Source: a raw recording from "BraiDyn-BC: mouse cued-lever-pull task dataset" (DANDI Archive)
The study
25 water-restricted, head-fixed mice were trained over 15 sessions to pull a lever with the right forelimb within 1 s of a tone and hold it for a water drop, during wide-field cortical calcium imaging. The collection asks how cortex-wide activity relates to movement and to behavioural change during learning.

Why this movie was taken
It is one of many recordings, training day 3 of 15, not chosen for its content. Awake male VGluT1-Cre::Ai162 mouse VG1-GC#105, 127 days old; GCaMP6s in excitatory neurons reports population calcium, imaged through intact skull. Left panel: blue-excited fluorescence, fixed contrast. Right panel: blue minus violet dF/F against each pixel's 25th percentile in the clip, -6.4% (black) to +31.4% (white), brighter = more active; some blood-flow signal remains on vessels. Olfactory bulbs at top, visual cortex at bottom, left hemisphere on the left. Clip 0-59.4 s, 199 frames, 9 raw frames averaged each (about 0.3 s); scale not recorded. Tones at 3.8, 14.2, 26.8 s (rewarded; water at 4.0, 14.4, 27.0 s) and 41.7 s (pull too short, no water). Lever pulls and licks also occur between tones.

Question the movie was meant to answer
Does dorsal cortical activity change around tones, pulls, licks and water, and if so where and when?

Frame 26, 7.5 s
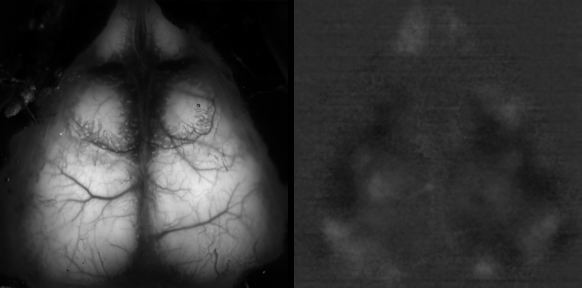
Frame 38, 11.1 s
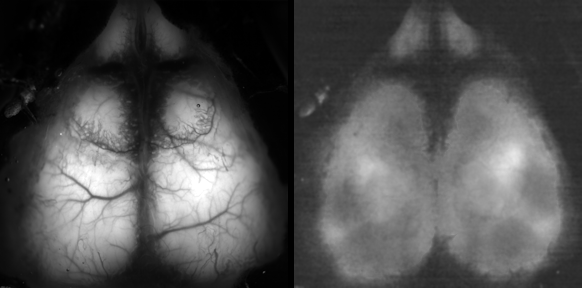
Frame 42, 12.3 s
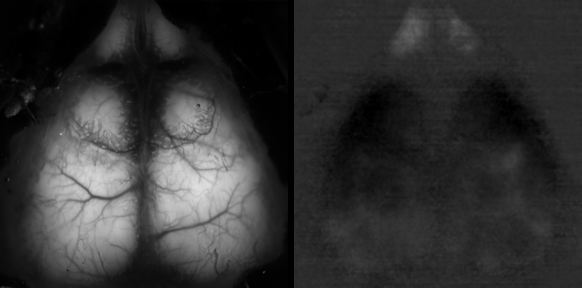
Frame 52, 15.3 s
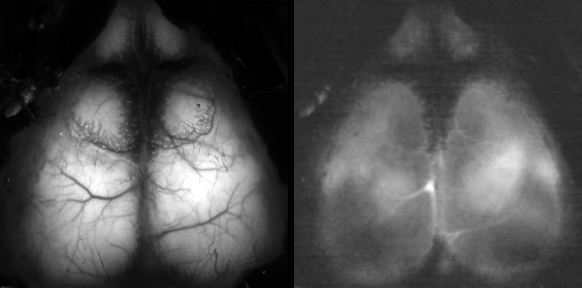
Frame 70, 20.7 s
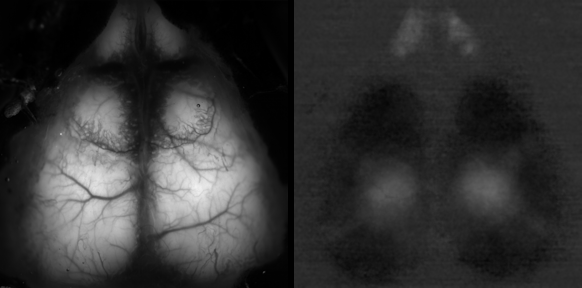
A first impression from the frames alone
Frontal undershoot is deep after most unrewarded bursts but weak or missing after rewarded ones. Frames: anterolateral frontal cortex falls well below its usual low level at 12.3, 20.7, 24.9-25.2, 36.9-37.2, 44.4, 47.4 and 51.3 s, all after pulls without water. After the first and third rewards it is shallow or spared: at 7.5 s the frontal dip is faint, and at 31.8 s the dip lies mainly behind it, in lateral and posterior cortex. At 18.6 s, after the second reward, visual rather than frontal cortex is low. Inference: licking-related frontal cortex may be actively shut off when no water arrives, or held up by consumption and outcome signals when it does. This is an outcome contrast the summary left unresolved. Caveats: uncued bursts at 9.9 and 33.9 s have only mild frontal dips, and rewarded bouts have longer licking, which could fill in the dip through slow GCaMP6s decay.

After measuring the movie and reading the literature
Frontal dip after movement occurs despite reward
After this mouse stopped pulling and licking, the front of its cortex briefly fell below its usual low level; in one short clip the dip was smaller after two of three rewards, but five training days later three of four rewarded bouts were followed by equally deep dips, so a missing reward is not needed for it.

First, what could not be tested: no trials here are matched for licking, movement is known only in 2-s bins, and this session has no video. The cause of the dip is therefore untested.

When this mouse stops pulling and licking, the anterolateral frontal signal falls below the clip's baseline about 1-2.5 s later. The reader saw this correctly: the named frames read -3.5 to -5.4%, among the lowest 18 of 199, on both sides and in the blue fluorescence before subtraction. Because the baseline is each pixel's 25th percentile, about a quarter of frames are negative in any region; the dip is not shown to lie below rest.

The contrast with reward is weaker than described. Deep dips (below -3%) follow 8 of 10 unrewarded and 1 of 3 rewarded bouts (p=0.08, or 0.03-0.11 over frontal regions). The second reward is not spared: -3.4% at 18.4 s, cut off by the next pull. Two unrewarded bursts dip only -0.5 and -2.6%.

The deciding test is the same mouse on day 8: 3 of 4 rewarded and 5 of 9 unrewarded bouts dip deeply (p=1.00). Mice 125 and 116 show no significant effect, though they lean the same way. Two movies without detected licks or rewards also show frontal drops to -8%. Missing water is not needed for the dip.

In this mouse the dip goes better with what the body does next. Over both days, 14 of 15 bouts followed by low movement dip deeply against 3 of 11 followed by more movement; in the low-movement group, 3 of 3 rewarded and 11 of 12 unrewarded do. All three rewarded bouts in this clip fall in the higher-movement group, so the clip alone cannot separate reward from movement. Against this account: frontal signal and movement correlate in only 3 of 6 movies; among unrewarded bouts movement hardly ranks depth (rho 0.28, p=0.25); the cuts were chosen after seeing the data; and a reward term of 1.9+-1.1% remains in this clip. An earlier next pull and blood-flow signals, which brighten midline vessels after rewards, may also contribute.

The source paper describes secondary motor cortex returning quickly to baseline after pulls; the passages read do not split by outcome. PMC8285666 already describes movement-dominated cortical activity and lick-related suppression. What is left as new is only a possible day-3 outcome effect, which I judge unlikely.

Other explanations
(1) Longer activity and earlier next pull after water: a second frontal hump in main (about 6, 16-18, 29-30 s) delays the fall, and the next pull comes after 2.1-2.5 s against mostly 2.8-4.2 s. Dip depth goes with gap to the next pull (rho -0.63 or -0.31 in main by definition of bout; -0.67 mouse 125; -0.68 day 8; only -0.17 mouse 116). Hard to separate from the best explanation; likely contributes, 0.5 (overlapping).
(2) Active shut-off by absent water. For: main 8/10 against 1/3, p 0.03-0.11; partial coefficient remains. Against: day 8 rewarded 3/4 deep, unrewarded 5/9 deep; frontal drops of -3 to -8% also occur in 2 of 2 movies with no detected licks and no rewards. 0.06.
(3) Blood flow or brain motion: midline vessels brighten after all three rewards, and blue minus corrected is about +1 to +2% after rewards against about 0 to -2% after several unrewarded bouts, so part of the contrast may be non-neuronal; contrast is larger in raw blue. Contributor 0.25; sole cause 0.05.
(4) Chance with 3 rewarded bouts in one excerpt: 0.4, overlapping.
(5) Rebound scaled to burst peak: rho 0.41, -0.30, -0.39, 0.47 in four movies, none significant. Not supported.

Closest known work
Nearest opened: PMC12307678 (source, passages): same task and data; MOs returns fast to baseline after pulls. Left over: the outcome split, which did not hold up here. 
PMC8285666 (opened, passages): wide-field imaging in licking mice; delay-period cortical activity largely correlates with movement and becomes focal to ALM in quiet trials; orofacial cortex is transiently suppressed when licking is withheld. Differs: delay after a whisker cue, not end of a bout or missing reward. 
PMC3622888 (opened, passages): reward-related activity in rat medial prefrontal cortex driven by consummatory licking; other species, area and method. 
PMC12488484 (opened, passages): mouse M1 corticostriatal boutons selective for rewarded or unrewarded lever pushes; single boutons, no net frontal dip described in the passages read. 
PMC5001708 (search abstract only): monkey premotor and motor firing rises when reward is absent. 
Not read: Kondo and Matsuzaki 2021 (source ref. 18, outcome history in frontal cortex, same authors); PMC6768091 (not in the open collection).

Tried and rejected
Dip window cut at the next pull, or fixed (0.3-2.7, 0.5-2.5, 0.3-3.5 s): the contrast stays in main and stays absent on day 8. Four frontal ROIs: main p 0.03-0.11, day 8 p 0.41-1.00. First left ROI lay partly off the brain and was replaced. The 29.5 s pull as its own bout (p 0.15-0.23) or as the end of the rewarded bout (p=0.08); I report the second, which favours the reader. Trough depth against half-width is inconsistent in sign (0.58, -0.73, 0.68, 0.71). A general 'dip tracks stillness' claim was tried in a check and dropped: the correlation is absent in 3 of 6 movies. Deep-dip and movement cuts (-3%, 0.8) were chosen post hoc. No paper with an outcome-dependent wide-field frontal undershoot was found.

